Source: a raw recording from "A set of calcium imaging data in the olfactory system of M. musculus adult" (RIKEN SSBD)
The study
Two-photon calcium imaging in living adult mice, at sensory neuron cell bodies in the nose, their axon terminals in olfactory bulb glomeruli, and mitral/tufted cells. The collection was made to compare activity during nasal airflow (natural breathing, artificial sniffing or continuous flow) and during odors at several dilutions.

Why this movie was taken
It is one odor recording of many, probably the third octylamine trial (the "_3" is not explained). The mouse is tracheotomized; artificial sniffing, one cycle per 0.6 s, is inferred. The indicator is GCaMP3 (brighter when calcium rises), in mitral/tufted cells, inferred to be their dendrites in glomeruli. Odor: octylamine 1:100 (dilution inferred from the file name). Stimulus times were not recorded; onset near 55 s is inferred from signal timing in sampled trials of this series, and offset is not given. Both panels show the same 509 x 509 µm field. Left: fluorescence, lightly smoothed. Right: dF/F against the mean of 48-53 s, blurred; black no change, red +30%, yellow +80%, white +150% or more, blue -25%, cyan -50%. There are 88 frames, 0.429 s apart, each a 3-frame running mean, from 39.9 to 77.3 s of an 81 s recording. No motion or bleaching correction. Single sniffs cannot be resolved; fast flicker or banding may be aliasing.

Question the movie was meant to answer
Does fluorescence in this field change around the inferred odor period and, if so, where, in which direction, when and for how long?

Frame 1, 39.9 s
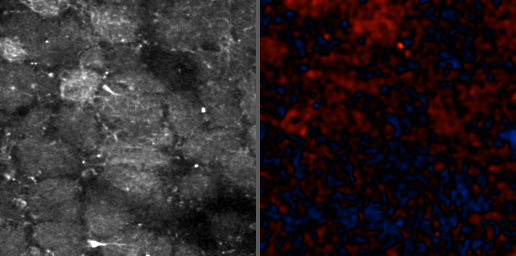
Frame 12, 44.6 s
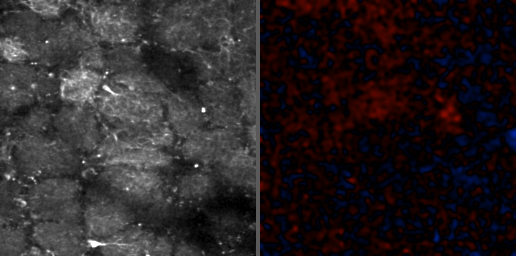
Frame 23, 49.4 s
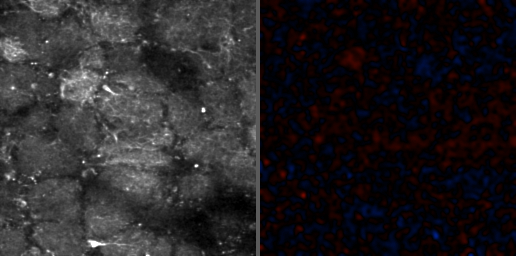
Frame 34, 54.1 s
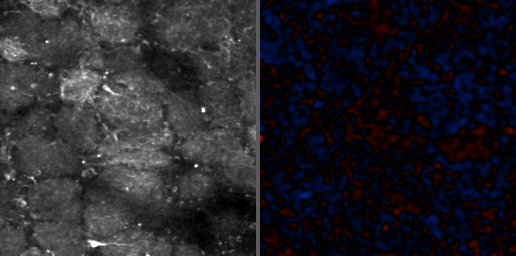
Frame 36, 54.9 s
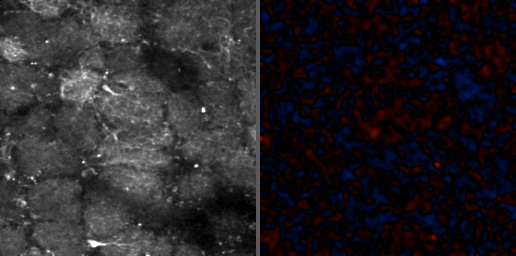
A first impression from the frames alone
The glomerulus with the slow pre-odor swell is the one that later responds late and does not switch off. Seen: the patch that is faintly raised from the first frames and peaks near +8% at 45.1-45.9 s has the same tapered outline and place as the flanking glomerulus that fills at 56-58 s and still averages about +55% at 77.3 s. The notes treat these as separate events. Inference: if this is a late octylamine trial, as the file name suggests, the early swell could be the tail of the previous exposure, with the dendrites still driven by traces of a sticky amine; the glomerulus could instead have intrinsically slow excitation. Established: some amine-sensitive receptors (TAARs) are very sensitive and map to dorsal glomeruli; assigning this glomerulus to one is a guess. Against residual odor: the swell peaks several seconds into the movie instead of decaying steadily, and it lacks the sniff beat that the late response carries. Residual odor would also contaminate the baseline of repeated trials.

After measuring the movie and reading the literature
Same glomerulus, but leftover odor is not supported
The patch that looked slightly bright before the odor is the same smell-processing unit that later responds slowly and for a long time, but that unit drifts up and down by a similar amount before the odor in all three trials, so spontaneous drift explains the early swell better than leftover odor, which is not fully excluded.

First the limits: the decisive tests of leftover odor (time since octylamine, a blank, another odor, a detector at the nose) cannot be run. The record gives no trial order, intervals or stimulus times, and only three octylamine trials of one field were available.

The reader's observation is right. The patch that is bright around 45 s in trial 3 is the glomerulus that later responds slowly and does not switch off: 94% of the swell lies inside the outline drawn from the late response and the centroids agree to under a pixel. Tissue does not move, and the surroundings brighten far less. The late response is present in 3 of 3 trials, with half-peak at 57.5 s, a peak of 123-135% and 55-65% remaining at the end.

The carry-over reading is not supported. The 45 s swell occurs in 1 of 3 trials; in the other two the glomerulus is slightly dark then. Its overall pre-odor level, relative to unresponsive tissue, is 1.074, 1.075 and 1.077, with errors of 1-2%. In fairness to carry-over, the first half of trial 3 does stand 4-5% above the other trials and falls with time. But trial 2 shows no such rise, trial 3 peaks mid-window, and it then drops 4-5% below the other trials, which fading residue would not do.

Ongoing drift fits better. With a freely chosen baseline, this glomerulus shows events of 10.0, 7.5 and 10.0% in the three trials, cresting at different times. In trial 3 the 48-53 s baseline fell in a trough, which roughly doubled the apparent height. The drift is shared between separated parts of the glomerulus in 3 of 3 trials (r 0.80-0.92), so it is signal, though a 0.44 correlation with a distant patch in trial 3 says part is field-wide. It is not commonplace: only 2 of 246 circle-trials elsewhere match the swell, and none of 25 separate ROI-sized patches matches its free-baseline contrast.

Display processing contributes. The 3-frame mean smooths time, the excerpt starts at 39.9 s and hides what came before, and the short baseline inflates the swell. None of these can create a change confined to one glomerulus.

Spontaneous glomerular transients and slow, prolonged odor responses are both in print (PMC8059884). A slow circuit behind both the drift and the late response is untested as a mechanism; over 13 regions neither size nor slowness of drift predicts persistence. What drives the drift, and which receptor this glomerulus serves, remain unknown.

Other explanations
1. Residual octylamine from an earlier trial (about 8%). The decisive tests - trace against time since octylamine, a blank or another odor, the first exposure, a detector at the nose - cannot be run with the files available. FOR: same outline; response still +55-65% at clip end; an exponential-plus-constant fit over a short window leaves a plateau near 50%; first half of trial 3 is 4-5% above trials 1 and 2 with a falling slope. AGAINST: trial 2 shows no such rise though it should also follow an octylamine trial; trial 3 peaks at 45.5 s rather than decaying, then falls below the other trials' level, which residue fading to normal would not do; in trial 3 early and late maps outside the ROI correlate -0.34. Not excluded: a shorter gap before trial 3, constant contamination, earlier dilutions.
2. Intrinsically slow excitation causing both drift and late response (about 6%). FOR: highest autocorrelation at 1.3 s (0.32) of 13 regions. AGAINST: 0.06 by 2.1 s; over 13 regions neither 2.1 s autocorrelation nor SD predicts persistence (rho 0.10 and 0.21, p 0.75 and 0.49).
3. Motion, focus, bleaching or field-wide brightness alone (about 4%): no shift, and ring and field change less, but a shared part exists.
TAAR identity: not testable here.

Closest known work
Nearest opened: PMC8059884 (passages), imaging of glutamate input and calcium in mitral/tufted dendrites. Same: spontaneously occurring transients in a glomerulus without odor, and prolonged or slowly facilitating responses that return slowly after offset and differ between glomeruli for one odor. Differs: other indicators, odor presentations of seconds, and no comparison in the passages read of pre-odor drift with response persistence. Left as new: only that one glomerulus here shows both, which is one example.
PMC3610170 (opened, passages): mitral/tufted glomerular fluorescence follows sniffing even in clean air; no link to a later response in the passages read.
PMC4585128 (opened, passages): 30 s odor exposure reduces later glomerular responses for minutes; habituation, not a raised baseline.
PMC6056506 (opened, passages): TAAR glomeruli are the most sensitive amine-responsive dorsal glomeruli, and residual odorant is flushed from the olfactometer; makes carry-over plausible but does not test it here.
PMC6597857 (abstract opening in search only): artificial inhalation with two-photon imaging across bulb cell types.

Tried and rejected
Carry-over as a stepwise rise in the whole pre-odor level from trial 1 to 3: not seen, but standard errors are 1-2%, and my first wording of equality to 0.2% overstated it. Carry-over as an early elevation: seen in trial 3 only, not trial 2. Early elevation mapping onto persistently responsive tissue: rank correlations negative or near zero. Slow fluctuations predicting persistence: rho 0.10 over 13 regions. A patch analysis gave rho 0.63 between pre-odor SD and the size of the late change, and -0.27 with its sign; patches and trials are not independent and dim tissue inflates both, so neither was accepted. Earlier interleaved-block split could leak through smoothing, so separated parts were used instead. Lack of a sniff beat in the swell was not used as evidence: detrended fast ripple exists before odor too (SD 2.6-3.4% against 3.8-5.4% late), and sniffs are aliased.

